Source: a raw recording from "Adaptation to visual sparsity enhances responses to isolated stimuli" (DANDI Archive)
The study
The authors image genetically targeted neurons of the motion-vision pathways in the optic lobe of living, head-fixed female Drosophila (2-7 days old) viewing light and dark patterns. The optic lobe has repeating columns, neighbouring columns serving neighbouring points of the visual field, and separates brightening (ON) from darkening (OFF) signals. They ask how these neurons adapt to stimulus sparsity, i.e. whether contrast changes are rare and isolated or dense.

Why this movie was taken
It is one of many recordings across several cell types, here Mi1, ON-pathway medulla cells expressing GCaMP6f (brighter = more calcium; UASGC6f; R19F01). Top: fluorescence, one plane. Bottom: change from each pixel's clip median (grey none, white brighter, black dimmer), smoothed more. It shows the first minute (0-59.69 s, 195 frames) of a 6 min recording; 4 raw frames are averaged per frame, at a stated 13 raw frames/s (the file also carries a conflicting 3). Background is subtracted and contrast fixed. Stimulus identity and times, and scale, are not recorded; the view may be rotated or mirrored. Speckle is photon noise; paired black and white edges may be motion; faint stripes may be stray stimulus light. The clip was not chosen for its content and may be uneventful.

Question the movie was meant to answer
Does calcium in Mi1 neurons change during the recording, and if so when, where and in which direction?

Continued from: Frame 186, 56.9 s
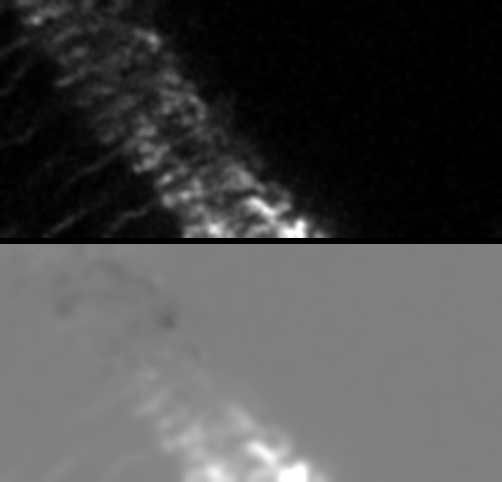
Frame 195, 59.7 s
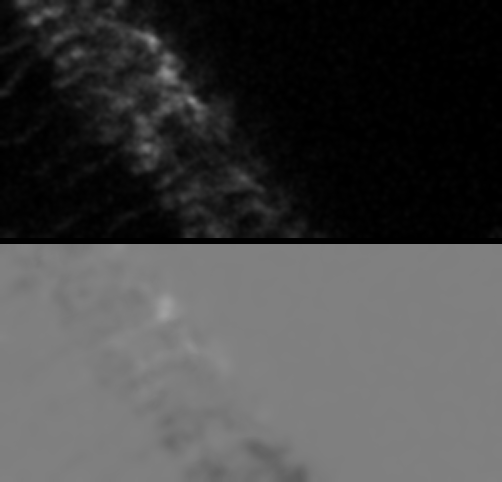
Mi1 columns shut down from the upper end of the band toward the lower end, then the two ends settle at different levels. At 57.2 s the lower terminals and elongated arbor are fading but still strongly active, while most upper arbors are below their clip medians. By 57.8 s nearly all columns are low and only the extreme lower terminal, last to be recruited, lingers slightly above. This fast loss, trailing the passage, fits a bright feature leaving each column's point and L1 inhibition returning.

By 58.5 s upper arbors have recovered to around their medians while lower ones sink further. Most lower columns recover slightly by 59.7 s but stay suppressed, and the extreme lower terminal does not recover at all. Weak brightening at the upper columns' points probably explains the difference, but slow recovery from inhibition could too. A spot at the outer edge of the upper-middle arbors ends modestly raised; paired bright and dark edges near it at 58.5-59.1 s suggest tissue shift contributes.

Mi1 calcium thus rose and fell repeatedly over the minute, first in a band-wide 2 s beat, later cluster by cluster and in sweeps both ways. So regular a pattern points strongly to visual drive, which without stimulus times remains an inference.

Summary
Mi1 neurons carry brightening signals from single points of visual space to T4. In other work, L1 inhibits them through glutamate during darkening, and brightening lifts that inhibition, with GABA receptors contributing (PMC6845231). Here Mi1 calcium rose and fell repeatedly in arbors and incoming neurites. A start-up transient decayed smoothly by 3.7 s. Seven band-wide pulses followed, one every 2.0 s from 4.2 to about 17.5 s, starting together in all columns but stronger and longer at the lower end. From 18.5 to 26 s calcium rebuilt cluster by cluster. It stayed weak and nearly flat from about 31 to 36 s.

Four orderly sweeps stood out: upper to lower end near 27 s, lower to upper near 39 and 46 s, upper to lower near 56 s. The first two took about 0.9 s, the last two about 1.5 s. Deep troughs came near 43 and 49 s. Full-field flashes and then moving bright features probably drove these changes through L1, but no stimulus record confirms it.

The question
Yes: Mi1 calcium changes, in both directions, throughout the minute. The movie answers when, where and which way clearly for changes relative to each pixel's clip median, but says nothing direct about cause. Nearly all columns are high in each early pulse and at 27.1 s, and low at 48.3 s. At 39.7 s the upper columns are strongly active while lower ones are barely raised, so the change is also column-specific. At 59.7 s the lower columns are suppressed while most others sit near their medians; the raised spot at the outer edge of the upper-middle arbors may partly reflect tissue shift. Return to earlier levels and opposite changes in neighbouring columns rule out bleaching or movement as the main cause. Pulse size grows over the first three or four pulses and then holds, but adaptation to sparsity cannot be judged without stimulus times.

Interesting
First, the 2 s beat and the sweeps look programmed: two speeds, each in both directions. In another fly of the data set, OFF-pathway Tm2 cells pulse on the same beat, rising as Mi1 falls, and sweep at about the same four times with the same alternation of direction. Shared visual drive is therefore far likelier than spontaneous waves, with direction left for T4 to extract. Recording in darkness and with bars of known direction and speed would settle it.

Second, calcium falls fast, then sinks slowly, and the lower terminals bottom out at about 0.3 of their medians in both late troughs. Mi1 may approach a floor set by sustained inhibition; indicator insensitivity at low calcium is as likely. Because losing GluClα from Mi1 alone leaves its brightening responses intact (PMC6845231), voltage imaging while silencing L1 would be the better test.

Third, the extreme lower terminal stays low beside active neighbours at 20.9 s and 53.2 s, yet later responds strongly. Delayed local input is likely; column-specific adaptation or lateral inhibition is possible. Mapping its receptive field, then repeating identical flashes at sparse and dense intervals, would distinguish these.

